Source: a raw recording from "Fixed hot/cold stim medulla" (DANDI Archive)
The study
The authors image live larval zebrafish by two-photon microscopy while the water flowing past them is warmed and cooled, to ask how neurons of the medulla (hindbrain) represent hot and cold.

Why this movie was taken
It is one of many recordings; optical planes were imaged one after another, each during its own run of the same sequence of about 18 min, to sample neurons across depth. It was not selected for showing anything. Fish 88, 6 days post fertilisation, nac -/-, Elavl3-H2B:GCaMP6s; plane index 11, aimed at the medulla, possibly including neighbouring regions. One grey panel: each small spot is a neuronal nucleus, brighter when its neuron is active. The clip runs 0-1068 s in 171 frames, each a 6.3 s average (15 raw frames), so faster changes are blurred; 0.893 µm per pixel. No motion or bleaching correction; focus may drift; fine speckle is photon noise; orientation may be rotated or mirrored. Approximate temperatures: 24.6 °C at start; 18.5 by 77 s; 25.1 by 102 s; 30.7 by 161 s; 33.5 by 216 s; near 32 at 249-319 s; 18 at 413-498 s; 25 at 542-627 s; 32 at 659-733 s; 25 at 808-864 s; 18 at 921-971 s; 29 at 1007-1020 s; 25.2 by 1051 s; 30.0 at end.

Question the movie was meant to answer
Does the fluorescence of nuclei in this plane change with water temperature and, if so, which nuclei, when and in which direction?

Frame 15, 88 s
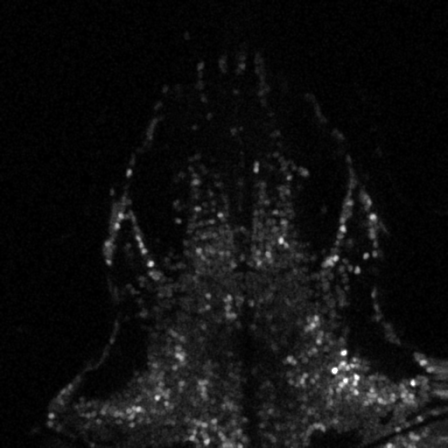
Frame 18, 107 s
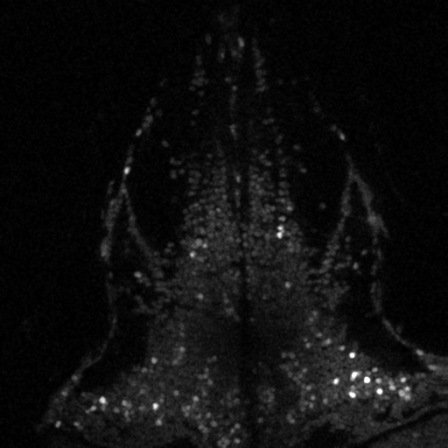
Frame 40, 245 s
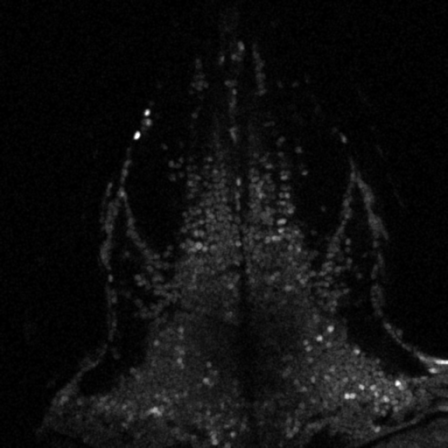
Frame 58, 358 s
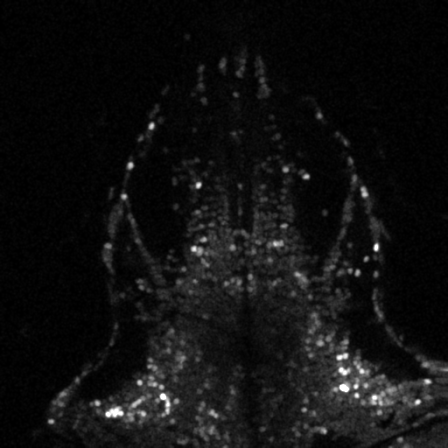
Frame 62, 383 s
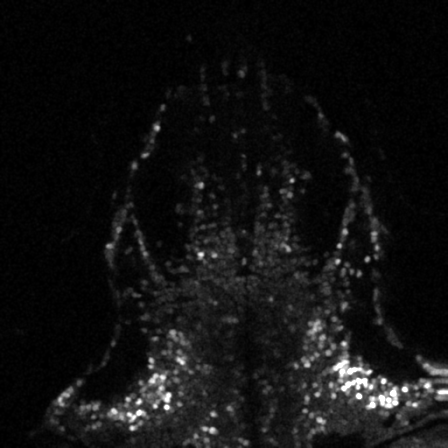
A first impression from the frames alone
A sustained warm pair in the lateral strand, seen clearly on one side only. Seen: the pair is intense through both 32 °C holds (239-333 and 685-760 s), much dimmer at 25 °C (578-609 s) despite similar outlines, and not conspicuous in cold. Unlike the wings it does not visibly adapt within the hold. Inference: a sparse tonic heat-level channel beside a large phasic cooling population, an asymmetry of coding within one plane. Only faint nuclei lie at the mirrored position, probably because the plane is tilted. Brief brightening on warming from cold suggests some rate component.

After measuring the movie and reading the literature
Warm-activated hindbrain cell pair, not purely tonic
In one larval zebrafish, two nerve cells in a thin lateral strip of the hindbrain lit up in every warm period that could be checked, but they also responded to warming from cold and then faded at a steady 25 °C, so they are not a simple thermometer for heat.

Two nuclei in the left lateral strand are bright during both 32 °C holds. Three limits come first. The imaged plane moves with water temperature, and no cold frame reaches this depth, so silence in cold cannot be tested. There is no tail record or depth stack. The pair was seen in one plane of one fish.

Depth-matched frames support a warm response. In 3 of 3 matched warm episodes both cells are brighter than in 5 of 5 cooler ones: A 425-709 against 70-272, B 518-710 against 71-303. Frames 21-23 and 30-32, under a minute apart, differ about six- to sevenfold while neighbouring nuclei barely change. Of 731 nuclei, A ranks first and B fifth for hot over 25 °C brightness, while the median nucleus does not change.

The coding claim is only partly right. A shows no clear decay through two of two holds; B may decay in the second. Saturated peaks could hide a modest fall. But after warming from 18 °C, A reaches about 300 at a steady 25 °C and falls to 63 while the depth match improves. That is adaptation. Both cells rise again before the logged second warming, so spontaneous or behavioural drive may contribute. A mixed response fits better than a pure level channel.

Is it one-sided? Undecided. In the same fish, 4 of 8 left strand cells but 0 of 6 right cells pass a strict test over all three warm episodes. Right cell R1 in plane 12 is bright in both 32 °C holds (342 and 264 against 55-90), yet dim at 29 °C (73). R2 and R3 behave similarly and decay in the first hold. Depth matching on the right is weaker. Left cell L1 in plane 12 passes; the cell at the same coordinates in plane 13 was equally bright once at 24-25 °C. A two-sided group is suggested, not shown.

Fish 89 does not repeat it: 0 of 5 strand cells pass. Fish 73 cannot be matched.

Could the processing have made it? Each frame averages 6.3 s, which blurs fast events but cannot create a several-fold change lasting over a minute. Smoothing of 0.8 px is smaller than a nucleus. The fixed contrast clips peaks. Lack of motion correction is the real danger, and residual depth error remains possible.

No source paper was found. The nearest paper I opened describes sustained warm and transient cool coding in mouse cortex. What is left as new is the location, in one fish. Cause, cell type and projection are untested.

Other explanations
1. Focus shift only. For: the shift is large and follows temperature, and hot frames match the hot-hold reference best. Against: several-fold change at similar match scores with neighbours nearly unchanged, and brightness falling at 25 °C as the match improves. About 0.08 as the main cause. It does explain the dips at frames 35-36 and 104-107, and makes darkness in cold uninformative.

2. Temperature-dependent sensor fluorescence or non-neuronal glow. Against: the median of 731 nuclei does not change, and A varies about 5-fold at a constant 25 °C. Below 0.03.

3. Pure tonic heat-level channel. For: little net decay in the 32 °C holds. Against: fading at 25 °C. About 0.25.

4. Motor, arousal or spontaneous drive. For: A and B fluctuate together in the holds (r 0.84, 0.73), which shared movement in depth could also give; both rise before the logged warming. Against: 3 of 3 warm episodes. No tail record. About 0.15 as main driver.

5. True left-right asymmetry. For: 0 of 6 right strand cells pass the strict test, and right cells R1-R3 in plane 12 are dim at 29 °C (73, 39, 24). Against: R1 is bright in both 32 °C holds (342, 264 v 55-90 at 24-27 °C), and R3 and plane 13 R0 are also brighter in both holds. The right-side depth match is weaker (0.72-0.78 v 0.84-0.89). About 0.15, undecided.

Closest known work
Nearest opened: PMC9946826, The cellular coding of temperature in the mammalian cortex (passages read). Same: sustained warm responses, cool responses that include a transient class, warming coded by absolute temperature and cooling by size of change, which it says agrees with primary afferents and spinal cord. Different: mouse cortex. Left as new: only the location in the larval fish medulla and the fading at 25 °C beside sustained firing at 32 °C, in one fish.

Not opened: PMC6078859, recalled as the larval zebrafish heat-circuit paper with adapting and persistent heat cells in the hindbrain; not in the open collection. Id and content are from memory, a lead only. If right, it would remove most of what is new.

PMC10624821, Drosophila thermosensory ON transients (abstract opening only): transient responses to temperature change, but in fly and independent of direction.

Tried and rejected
- Fixed-position traces over the whole movie: they mix depth with activity.
- Cold comparison for the pair: 0 matched frames.
- Plane 12 ratios of a check (right cells log2 1.28-2.33): rejected, because the 25 °C frames were poorly matched in depth. Redone in a check.
- My first claim of a two-sided group: narrowed, because 0 of 6 right cells pass the strict test. On the two 32 °C holds alone, R1, R3 and plane 13 R0 pass 1.5 times all cooler episodes; R2 fails through one bright frame at 25 °C (311), R344 fails at 25-27 °C (143), R340 fails (240 v 197).
- Left cells failing: plane 12 L3 (154 v 153) and Lc (111 v 106), plane 13 L2, and plane 13 L1, which is 324 at 24-25 °C (frames 18-24), as bright as at 29 °C (334).
- Clustering of warm cells (log2 above 1) at the strand apex: 4 of 6 v 35 of 748 (plane 11, p 9e-5), 5 of 11 v 38 of 657 (plane 12, p 3e-4), 3 of 16 v 34 of 682 (plane 13, p 0.048), fish 89 1 of 19 v 8 of 623 (p 0.24). The boxes were drawn after seeing the cells and the sets were not all depth-matched, so these are exploratory.
- Fish 89 (301,119): top of the ratio test but unrelated to temperature, correlation 0.02.

